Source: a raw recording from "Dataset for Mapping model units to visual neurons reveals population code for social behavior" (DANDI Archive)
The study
The authors ask how the types of lobula columnar (LC) neuron, which carry visual signals from the fruit fly's optic lobe to the central brain, together encode the sight of a female and guide male courtship. They silence LC types in courting males, model the behaviour, and image calcium in five types (LC6, LC11, LC12, LC15, LC17).

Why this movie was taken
It is one of many recordings made to measure LC responses to visual stimuli. A head-fixed male (4-7 days old, subject 210624) stood on an air-supported ball; a screen on his right showed moving spots and an animated female changing size, position and rotation. Stimulus times are not recorded. The tissue is an optic glomerulus in the right hemisphere, the massed axon terminals of one LC type (not named), with GCaMP6f, brighter when calcium rises. Left: fluorescence, fixed contrast. Right: smoothed rise above each pixel's 25th percentile in this clip. Single-plane two-photon; 59.7 s from near the session's end, 200 frames about 0.3 s apart, each averaging 15 raw frames. Sideways motion was corrected (edges mirrored); depth motion and bleaching were not. Speckle is photon noise. Scale unknown; the picture may be rotated or mirrored.

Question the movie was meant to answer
Does calcium in these terminals change during the session of visual stimuli, and if so when, where and how strongly?

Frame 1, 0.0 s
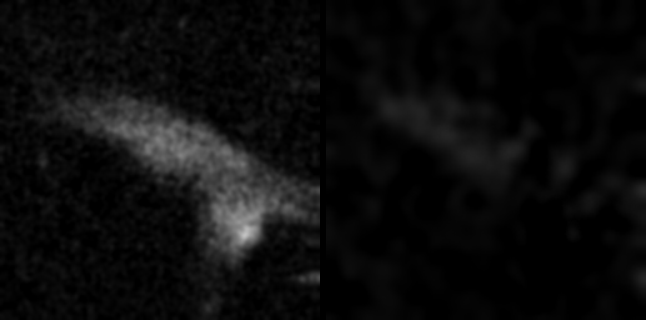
The terminals are close to rest, with calcium only slightly above their quiet level. Each LC neuron spreads its dendrites over a patch of the lobula and samples a small part of the visual field. Axons of one type converge in an optic glomerulus, where they synapse onto central-brain neurons. Known physiology predicts that a preferred stimulus depolarises the axons, opens voltage-gated calcium channels in their terminals and drives transmitter release. GCaMP6f reports that calcium, lagging by a fraction of a second and decaying more slowly. Because many axons mingle here, each patch of signal pools several cells.

The experiment asks whether spots and a moving, resizing female drive this population, and whether all its terminals respond alike.

GCaMP6f fills an elongated band of massed terminals that widens into a stubby lobe, with a thinner arm leaving beside it, perhaps the incoming axon tract. The lobe's brightest spot shows almost no rise over its own baseline, so it probably reflects dense membrane or indicator, or steadily high calcium, rather than a current response. Only the band carries a faint, diffuse rise, which could be weak activity, decay from an earlier response, or unbleached indicator at the start of the clip.

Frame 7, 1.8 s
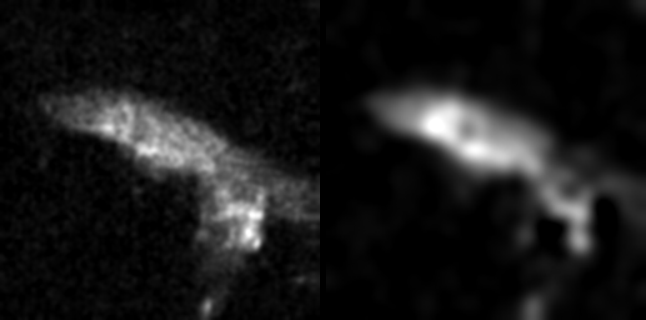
The terminals probably admit a real burst of calcium at 1.8 s, while the brain is still returning from a displacement. The slower first brightening is mostly movement. Over 0.9 s the end of the band away from the lobe gains about 70%, the lobe falls to roughly half its quiet level, and small bright profiles outside the glomerulus dim to about a third. Calcium in LC terminals should not dim those neighbours, so another depth has slid into view; the brain has begun to return by 1.5 s.

The second step is different. Within one 0.3 s frame the middle of the band climbs from about 30% to 85% above its quiet level, the lobe goes from about 24% below to 27% above, and a neurite beyond the lobe nearly doubles. The outside profiles are only partly restored, so the plane is still shifting, but a return should refill the lobe while draining the band. A joint gain fits action potentials opening presynaptic calcium channels. Fine strands and puncta also sharpen, as expected when active axons stand out against silent neighbours.

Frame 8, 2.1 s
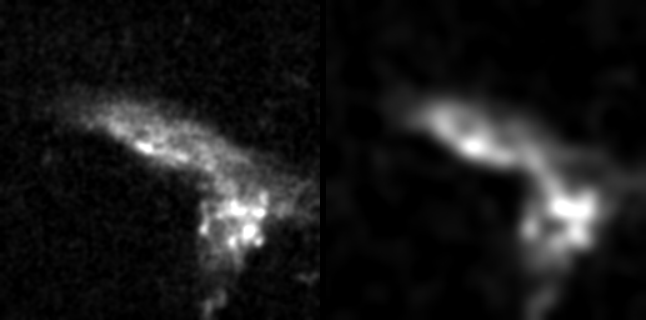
The terminals still hold raised calcium, now in the lobe as much as in the band, and the tissue is almost back at its usual depth. The small profiles outside the glomerulus have recovered nearly all their brightness, so the large loss in the band's far end, from about 170% to 100% above quiet, is partly the displacement ending. The lobe's rise grows over the same frame from about 27% to 66%, which combines its return to the plane with calcium entry.

The lobe resolves into bright puncta around a dimmer centre, with more on its band-side edge and one on its flank. These are probably boutons of a subset of active axons rather than new anatomy. The surrounding tissue looks close to normal, and the band's lobe-side margin stays about 86% above quiet, which a quiet brain returning to its usual plane would not produce. Because boutons of silent cells lie among the active ones, a response should look patchy like this.

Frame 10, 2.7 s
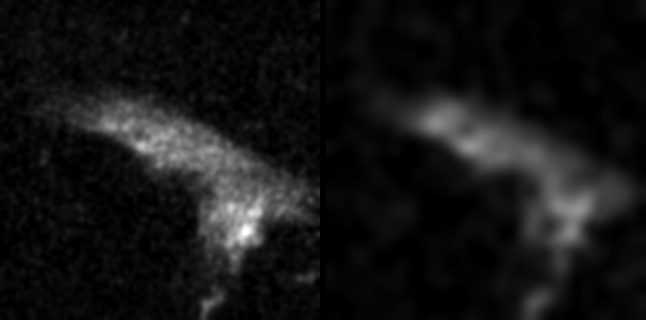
The terminals fall back as calcium is cleared. The lobe's rise shrinks from about 66% to 45% and then 33% above its quiet level, and the band's lobe-side margin from 86% to 67% and 45%, over 0.6 s. That is the stepwise relaxation expected when calcium channels close, the terminals buffer and pump the ion out, and GCaMP6f follows.

The small profiles outside the glomerulus keep nearly normal brightness through the fall, so a large depth movement is not needed to explain it. The puncta merge into a more compact lobe as the active boutons lose their contrast against silent neighbours, and the band evens out for the same reason.

The tip neurite stays about twice its quiet level, so not every process has relaxed. A moderate rise remains shared by band, lobe and neurite, which could be slow clearance or continued low-rate firing.

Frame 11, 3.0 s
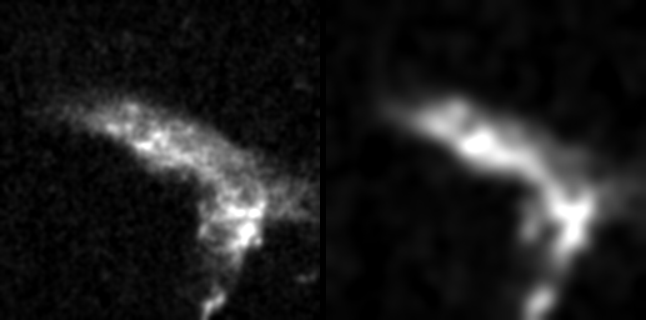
The terminals fire again: calcium jumps within one 0.3 s frame, on boutons already active about a second earlier. The lobe doubles its rise from about 33% to 64%, the band's lobe-side margin goes from 45% to about 100%, and the neurite beyond the lobe reaches more than three times its quiet level. The signal follows one path along the margin, through the lobe and into that neurite, while the band's opposite side gains less. A subset of bundled axons firing together would produce this, and GCaMP6f can rise this fast.

The lobe splits back into the same puncta and short strands seen at 2.1 s, and the arm beside it brightens modestly. The profiles outside the glomerulus stay near normal, so a return to a displaced plane is unlikely, although a slight shift remains possible. The margin spot is again the band's strongest point, which makes repeated entry into the same boutons the likeliest explanation.

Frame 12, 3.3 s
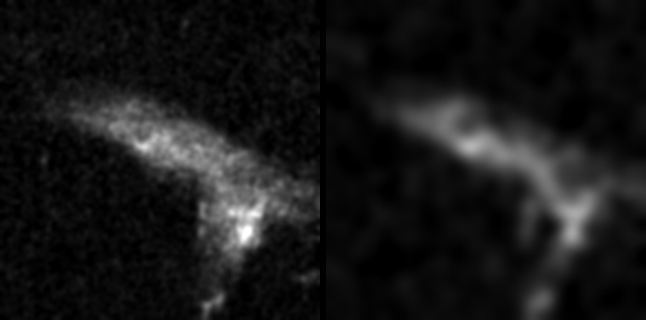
The terminals lose about half of their calcium rise within one 0.3 s frame, as a brief volley ends. The lobe drops from about 64% to 33% above quiet, the band's margin from 100% to 53%, and the neurite beyond from well over 200% to about 120%, all along the same branching path. That is what GCaMP6f should show once calcium channels close and the terminals buffer and pump calcium out. In other recordings, single LC-type responses seen with GCaMP6f span several hundred milliseconds [PMC9651947], so this pace is ordinary.

The lobe's dominant bouton, the short strand beside it, the flank punctum and the neurite all stay recognisable as they dim, and the tissue around the glomerulus does not change. A calcium decay is therefore better supported than a shift in depth. The blurring of the dimmer puncta fits active boutons sinking back toward the level of silent neighbours. The margin spot keeps residual calcium and shows no new entry.

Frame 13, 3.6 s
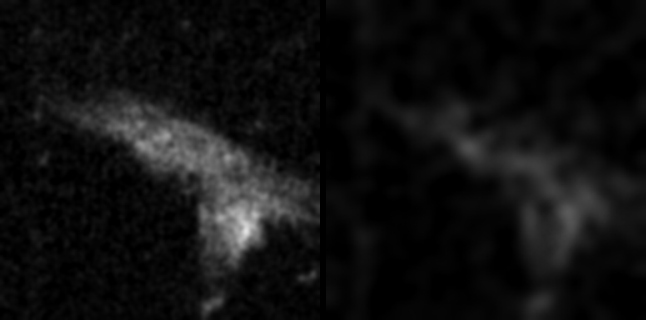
The terminals have cleared most of their remaining calcium, about 0.6 s after the jump at 3.0 s. Band and lobe now sit less than a fifth above their quiet level, and the fall again follows the whole active path, as expected when entry has stopped and the terminals are removing the ion.

The lobe's bouton and short strand merge into a broader, compact mass and the band evens out, as at 2.7 s. High signal has twice come with separate puncta and low signal with the compact lobe. Because profiles outside the glomerulus stay at normal brightness through this change, the simplest reading is that puncta are the active boutons, visible only while their calcium exceeds that of the silent terminals around them.

The two pulses, near 2 and 3 s, used the same boutons, so one group of axons was probably driven twice. Vision and activity linked to the fly's own movement remain possible sources. The tip neurite keeps the clearest residue.

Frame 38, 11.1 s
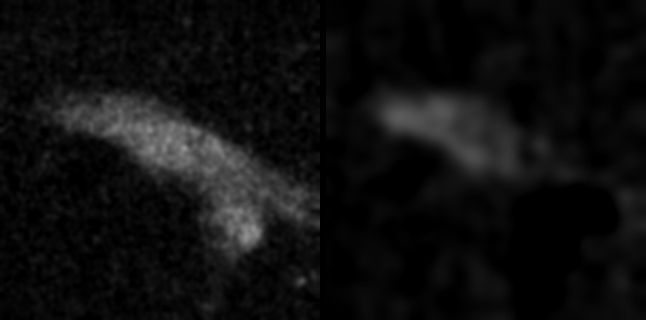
The terminals give one small pulse, rest for several seconds, and are then carried out of the plane. From 4.8 to 5.4 s the brain shifts, so the band's far end gains up to 60% while the lobe dips by about 20% at 5.1 s. At 5.7 s the tissue is back, and the lobe rises to about 24% above quiet, the band's margin to 46% and the tip neurite to 71%, before fading by 6.3 s. A brief, weak calcium response riding on the return explains this better than movement alone, because lobe and band are raised together.

From about 6.6 to 10 s both regions stay near their quiet level. Any visual input reaching these axons then evokes no clear response.

From 10.5 s the band's far end brightens, to about 56% by 11.1 s, while the lobe falls about 23% below quiet and the neurite fades. Profiles outside the glomerulus dim by roughly a third at the same time, so the brain has moved in depth, and no calcium entry is needed.

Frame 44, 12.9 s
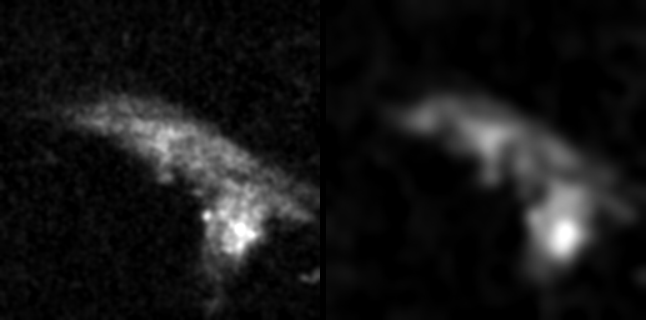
The terminals take up calcium strongly in the lobe once the brain has returned to its usual plane. Until 12.0 s the displaced state persists, with the band raised, the lobe about 20% below quiet and outside profiles dim. By 12.3 s those profiles have recovered, yet the band keeps a rise of about 30% and the lobe climbs to about 20% by 12.6 s, so weak calcium entry has probably already begun.

In the next 0.3 s the lobe jumps to about 60% above quiet, centred on its dominant bouton cluster, and the band's whole length gains further, including a small spur on its margin. The lobe keeps roughly its outline. Its bright core and a sharp punctum on its edge make an arrangement unlike the puncta of 2–3 s, so a different set of boutons is probably active.

The outside profiles dip slightly in this frame, so a small shift may add to the band's far-end gain; such a shift lowers the lobe, and cannot explain its surge.

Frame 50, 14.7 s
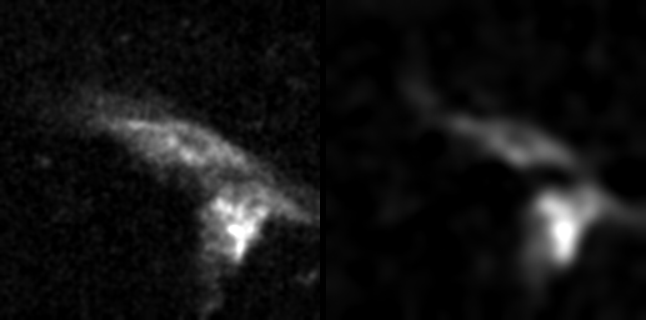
The lobe holds high calcium while activity passes from one set of boutons to another. The 12.9 s peak, about 60% above quiet, falls by a quarter in 0.3 s as the edge punctum and the band's spur fade. Instead of relaxing further, the lobe climbs again, to about 58% at 13.8 s and 64% at 14.1 s, and stays near 60% to 14.7 s.

Over the same second, two strands emerge in the band and a chain of round boutons brightens through the lobe toward its tip, in an arrangement that strengthens up to 14.7 s and shares little with the 2–3 s puncta. Profiles outside the glomerulus have normal brightness, so these are more likely newly active axons than a new depth, although a slight shift is possible.

The regions then diverge: the strands dim a little while the lobe's core stays high. GCaMP6f would fade within a few frames after one volley, so sustained or repeated firing in these axons probably maintains it.

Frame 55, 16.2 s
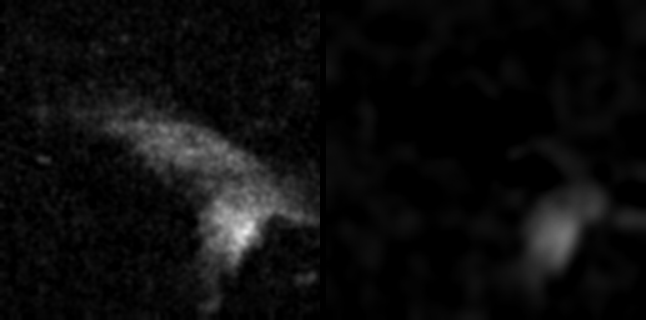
The terminals reach a second crest of calcium and then relax, after about two seconds of sustained activity in one set of axons. By 15.0 s both strands of the band brighten again, the arm beside the lobe gains and the lobe swells to about 70% above quiet, its highest level so far. The signal largely holds at 15.3 s, drops to about 42% by 15.6 s and declines more gently to 25% by 16.2 s.

The same chain of boutons persists through the crest and the first part of the fall, and the outline, arm and tip neurite stay in place, as expected if calcium channels close and the terminals clear the ion. The strands and puncta then dissolve into an even glow as active axons lose contrast against silent neighbours.

The late part is less clean. From 15.6 s the band's far end drops about 20% below its quiet level, and the brain shifts slightly in the direction opposite to that at 11 s, so movement probably exaggerates the contrast between a quiet band and a glowing lobe.

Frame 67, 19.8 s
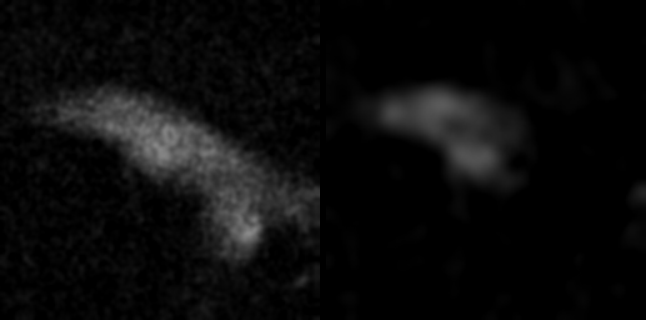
The lobe's terminals finish relaxing while the brain shifts first one way and then, abruptly, the other. The lobe sits about 20% above quiet from 16.5 to 17.4 s, rises to 29% at 17.7 s and reaches baseline by 18.6 s. This tail is too slow for GCaMP6f after a brief burst. Through it the band is well below its quiet level, and the lowest band, the lobe's brief rebound and the largest shift coincide at 17.7 s, so movement probably sustains much of the glow. Weak continued firing could add to it.

At 19.8 s the opposite happens within one 0.3 s frame: the band's far end gains about 50%, the lobe falls 31% below quiet and the tip neurite halves. Profiles outside the glomerulus lose about half their brightness as well, so the whole tissue has jerked out of the plane, as at 11.1 s. Calcium entry is not needed to explain this exchange.

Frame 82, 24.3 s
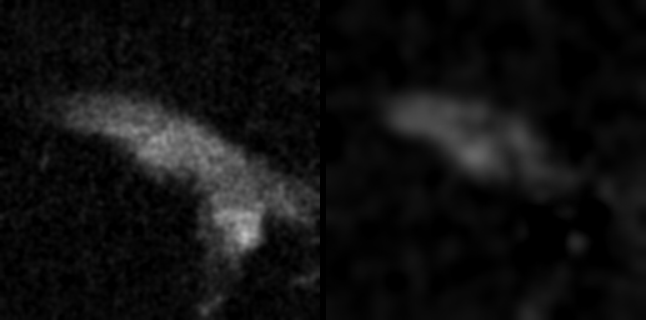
The terminals rest, then probably begin a calcium response while the brain is briefly displaced again. The jerk at 19.8 s lasts a single frame: at 20.1 s band and lobe are both at their quiet level. From 20.4 to 22.2 s the band's far end is mostly 25–30% up and the lobe mostly at or just below quiet, while small sideways shifts recur, so this weak glow is probably partial displacement rather than firing. By 22.8–23.7 s everything is quiet.

At 24.3 s the brain shifts sideways once more and the band's far end rises about 50%. Here movement is not the whole story. In displacements of this size the lobe drops 10–20% and its tip neurite dims, whereas now the lobe stays at its quiet level, the neurite gains about 40% and the half of the band next to the lobe gains too. Profiles outside the glomerulus dim only slightly. Early calcium entry into the axons of margin, neurite and lobe would offset the expected losses.

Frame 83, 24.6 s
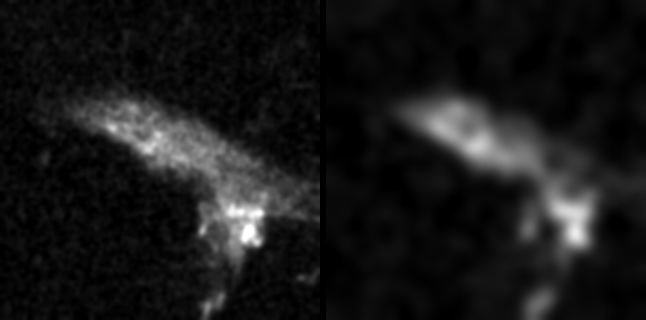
A volley of calcium sweeps through a subset of terminals within one 0.3 s frame, using the boutons that fired near 2 and 3 s. The lobe goes from its quiet level to about 45% above it, the band's margin to 73% and the tip neurite to nearly two and a half times its quiet brightness. Such joint gain along connected structures is what action potentials opening presynaptic calcium channels should produce, and GCaMP6f can rise this fast.

The row of puncta across the lobe's band side, the bright core, the separate punctum on its flank and the hotspots along the margin match the earlier episode closely. Meanwhile the shift of 24.3 s has ended, and profiles outside the glomerulus have their normal brightness and arrangement. The likeness therefore reflects the same axons firing again rather than a return to a displaced plane. The arm gains little, so the response is not shared by all the terminals. The brain's brief shift just before suggests that the fly moved, which could be linked to the activity or coincidental.

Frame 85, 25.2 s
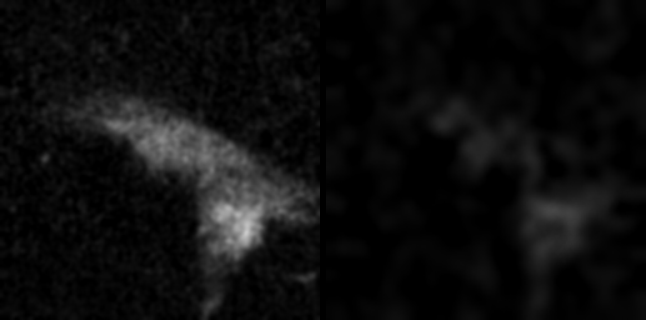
The terminals clear a brief volley, falling almost to rest within 0.6 s. The lobe's rise shrinks from about 45% to 30% and then 17% above quiet, the band's margin from 73% to 34% and 15%, and the tip neurite from about 145% to 90% and 26%. At 24.9 s the margin hotspot, the lobe's dominant bouton, its flank punctum and the neurite all stay recognisable as they dim, and the pace suits GCaMP6f once channels close and calcium is pumped out.

By 25.2 s the lobe is again one compact mass that absorbs the flank punctum. Profiles outside the glomerulus stay at normal brightness in both frames, so these are active boutons losing contrast rather than a plane returning.

The pulses near 3 and 24.6 s thus share form, boutons and timing, which favours repeated recruitment of the same axons. With no stimulus times, it remains open whether vision or activity linked to the fly's own movement drove them.

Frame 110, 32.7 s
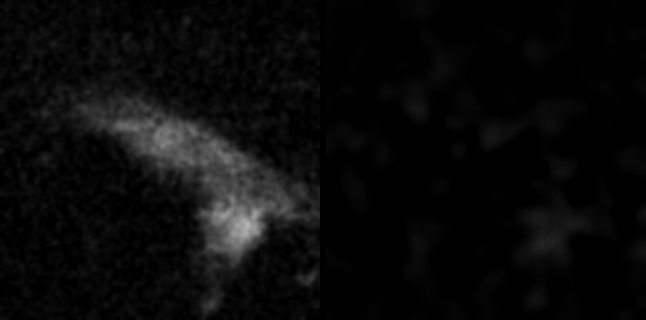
The terminals stay near rest for about 7 s, apart from two small pulses. At 26.4 s the lobe is slightly below quiet and the band's far half slightly above. At 27.0 s the lobe rises about 19%, and a row of patches along the band about 20–40%; the rise has nearly halved in the band by 27.3 s and is almost gone by 27.9 s. At 29.7–30.0 s a second pulse lifts the lobe about 20%, with the half of the band next to it and its margin, then fades over about a second.

In both pulses lobe and band gain together, with no large shift of the brain, whereas displacement makes one gain as the other loses. Weak calcium entry into some terminals is therefore the better reading, at perhaps a third to a half of the strength seen in the lobe at 24.6 s.

The small trade-offs around 26.4 and 28.8 s fit slight movement, and by 32.4–32.7 s the terminals are quiet. Any visual input in this stretch evoked no sustained response.

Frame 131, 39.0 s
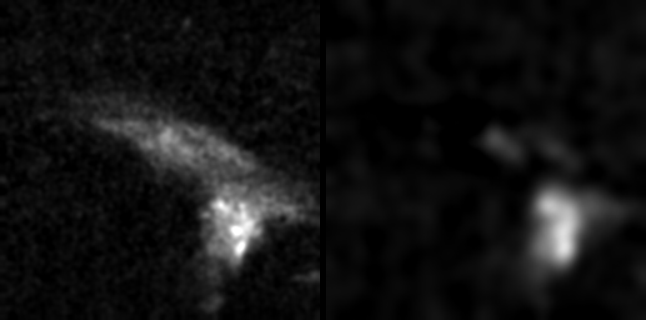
The lobe's terminals take up calcium strongly after several seconds of low activity, mostly on the boutons active at 13.8–15.3 s. First comes a brief pulse at 35.1 s, when the lobe gains about 27% and the tip neurite 37% for one frame, in an arrangement that partly resembles the 24.6 s volley. A low lobe rise of roughly 10–20% then lingers to 38.4 s with no matching rise in the band, so weak ongoing firing is possible.

Between 38.7 and 39.0 s the lobe jumps from about 25% to 55%. The gain follows a chain of round boutons from the lobe's band-side shoulder to its tip, with the arm and two short strands in the band, while most of the band stays at baseline. This arrangement matches the long response near 14–15 s closely and the 2–3 s and 24.6 s volleys hardly at all, and the tip neurite again does not join in. The same subset of axons is probably firing again. Profiles outside the glomerulus are near normal, so depth movement is at most a small contributor.

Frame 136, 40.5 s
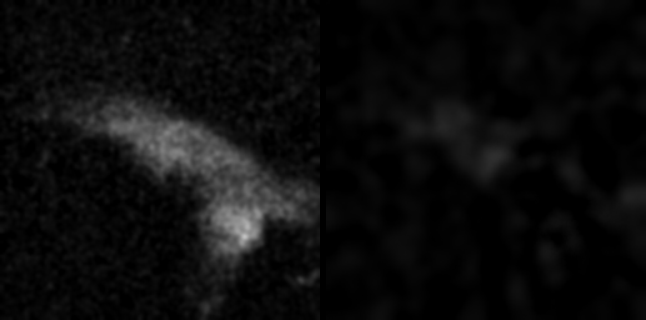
The terminals extend a calcium response from lobe to band, then clear it in about 1.2 s. At 39.3 s the lobe's boutons hold near their peak, about 50% above quiet, while the band jumps by some 35–45% along the two strands already faintly raised and in its far end, and the arm joins. Action potentials cross this distance in milliseconds, so the 0.3 s lag means different axons joining later; a slight dip in the brightness of surrounding profiles allows some movement in the far end's share.

The lobe barely falls at 39.6 s, to 45%, with its dominant bouton still sharp and the arm still raised, while the band has already lost about a third. The steep drop follows: about 20% at 39.9 s, 13% at 40.2 s and baseline at 40.5 s. Calcium channels closing and GCaMP6f relaxing explain this sequence, and the lobe regains its compact resting form as active boutons lose contrast.

The band's rise is almost gone at 40.2 s, so the faint glow at 40.5 s is a new, small gain rather than a remnant.

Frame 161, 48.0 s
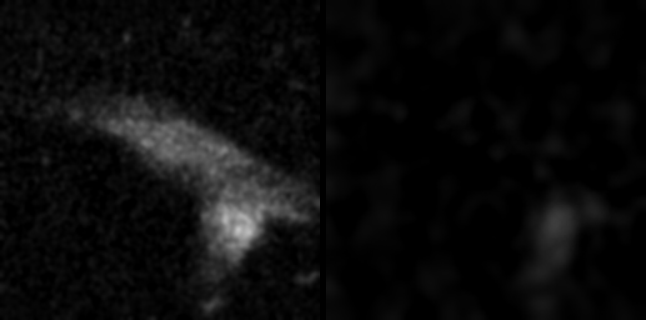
The brain is displaced twice, and the terminals add a small calcium pulse as it returns. At 41.7–42.0 s and again at 42.9–43.2 s the band's far end gains about 30–55% while the lobe drops 10–16% and its tip neurite fades. Profiles outside the glomerulus dim by about a quarter and the brain shifts sideways, so these exchanges come from movement in depth, as at 11.1 and 19.8 s.

Within the next 0.3 s, at 43.5 s, the outside profiles recover and the lobe goes to about 25% above quiet, the tip neurite to 69% and the half of the band next to the lobe to 22%. Regaining the plane would restore the lobe only to its quiet level, so calcium entry probably supplies the overshoot, much as at 5.7 s. The lobe's rise fades to about 6% by 44.4 s, and the tissue is quiet by 45.6 s.

From 45.9 s the lobe is at most about 10% up. At 48.0 s a faint rise centres on its core, which could be the start of new activity.

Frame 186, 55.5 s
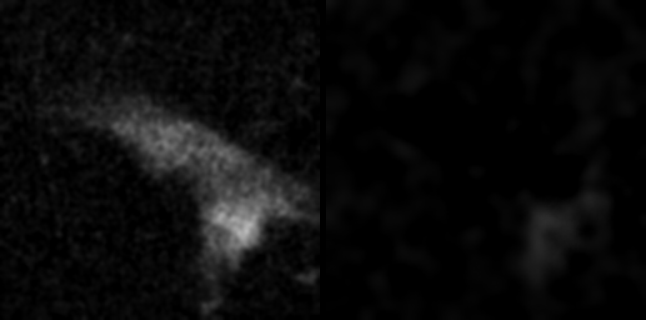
The lobe's terminals sustain a moderate calcium response for about 2.4 s. It starts at 48.3 s, when the lobe doubles its rise to about 24% above quiet, and holds between 19% and 29% until 50.7 s. The rise sits on the lobe's shoulder, the chain of boutons toward its tip and the arm, which peaks at about 33% at 49.5 s. The arrangement matches the responses near 14–15 and 39 s, so the same axons are probably active, more weakly.

The band joins only briefly at 49.5 s. GCaMP6f should fade within a few frames of one volley, so the plateau implies continued or repeated firing. Profiles outside the glomerulus keep their normal brightness and arrangement, which argues against movement as its cause. From 49.8 to 51.3 s, however, the brain shifts slightly in the direction that dims the band, so part of the difference between the regions at the end is movement.

The lobe relaxes to about 13% by 51.6 s. Around 52.8–53.1 s lobe, tip neurite and margin rise weakly together, possibly a small pulse, and by 55.5 s little remains.

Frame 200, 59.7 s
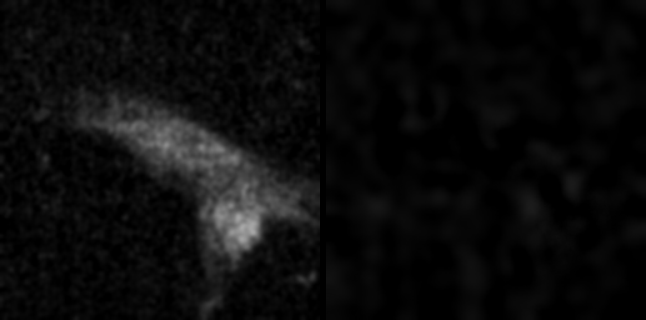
The terminals end the clip at rest, after one more displacement of the brain. From 56.4 to 57.6 s the band's far end gains 20–30% and its margin about 15%, while the lobe falls up to 17% below quiet and its tip neurite fades. The brain shifts sideways and profiles outside the glomerulus dim by about a fifth, as at 11.1, 19.8 and 42.9 s, so this is movement in depth. No pulse follows it: the band declines gradually, the lobe refills, and both are at baseline by 59.7 s.

Across the clip, the strong calcium responses fall into two families. Near 2–3 s and at 24.6 s, brief volleys ran along the band's margin, the lobe and the tip neurite. Near 13.5–15.6, 39 and 48.3–50.7 s, longer ones involved a chain of boutons in the lobe, the arm and strands of the band. Each family kept its own boutons, with the surrounding tissue near its usual appearance. That is better evidence for activity in distinct sets of axons than for movement, but what drove them stays open.

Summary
LC neurons of one type carry visual signals from the lobula into this glomerulus, where depolarised terminals admit calcium and release transmitter. GCaMP6f reports that calcium, pooled over many intermingled axons. The terminals mostly sat near rest, interrupted by two kinds of response. Brief volleys near 2 and 3 s and at 24.6 s ran along the band's lobe-side margin, the lobe and the tip neurite, raised the lobe about 45–65% above its quiet level, and decayed within about 0.6 s. Longer responses at 13.5–15.6 s (lobe up to 70%), 39.0–39.9 s (55%) and 48.3–50.7 s (about 30%) lit a different chain of boutons in the lobe, with the arm and strands of the band; at 12.9 s a third arrangement preceded the first of these. Smaller pulses came at 5.7, 27.0, 29.7–30.0, 35.1 and 43.5 s. Separately, the brain was displaced around 1, 5, 10.5–12, 19.8, 42–43 and 57 s. Then the band's far end brightened and the lobe dimmed, and at nearly all of these times profiles outside the glomerulus also dimmed. By 59.7 s the terminals were at rest.

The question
Largely answered for when, where and how strongly. Calcium very probably changes, because the surges recruit repeatable sets of boutons while tissue outside the glomerulus stays near its usual brightness and arrangement. The cleanest cases are 24.6–24.9 s and 48.3–50.7 s, when that tissue matches quiet periods; 2.1–3.3, 13.8–15.6 and 39.0–39.9 s are strong, with at most a slight shift. The 1.8 s and 12.9 s frames, and the tail at 15.9–18.3 s, are partly confounded by movement. The band–lobe exchanges are displacement, not responses. Strengths are relative to each region's quiet level, with no calibrated calcium scale. Without stimulus times, the movie cannot show that vision caused any rise.

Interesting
1. Two sets of boutons take turns. The lobe's fine pattern at 24.6 s matches that of 2–3 s (correlation 0.83), those at 39 and 49 s match 14–15 s (0.74 and 0.66), and the two families are uncorrelated. They may be axons viewing different parts of the scene, although most glomeruli show no retinotopy under the light microscope [PMC5293491], so position in the glomerulus does not give position in space. A slightly different depth in each family cannot be fully excluded. Volumetric imaging with a red structural marker and localised stimuli would test it.

2. Several responses follow a displacement within about a second: 1.8, 5.7, 12.9, 24.6 and 43.5 s. The displacements at 19.8 and 57 s had no such sequel, and the responses at 39 and 48 s had no such prelude. A movement of the fly could produce both through self-generated visual motion or a shared state, or the pairing could be chance. In other work walking suppressed LC11, LC12 and LC15 glomeruli but not clearly LC6 or LC17 [PMC9651947]. Ball tracking aligned to calcium, in darkness and with stimuli, would distinguish these.

3. The two families differ in duration: volleys of a few tenths of a second against responses of about one to two and a half seconds. Longer stimuli, sustained firing or slower clearance in those boutons could explain this. Clearance alone is unlikely, since the lobe fell from 45% to 20% in one frame at 39.9 s. Brief optogenetic activation would measure clearance directly.

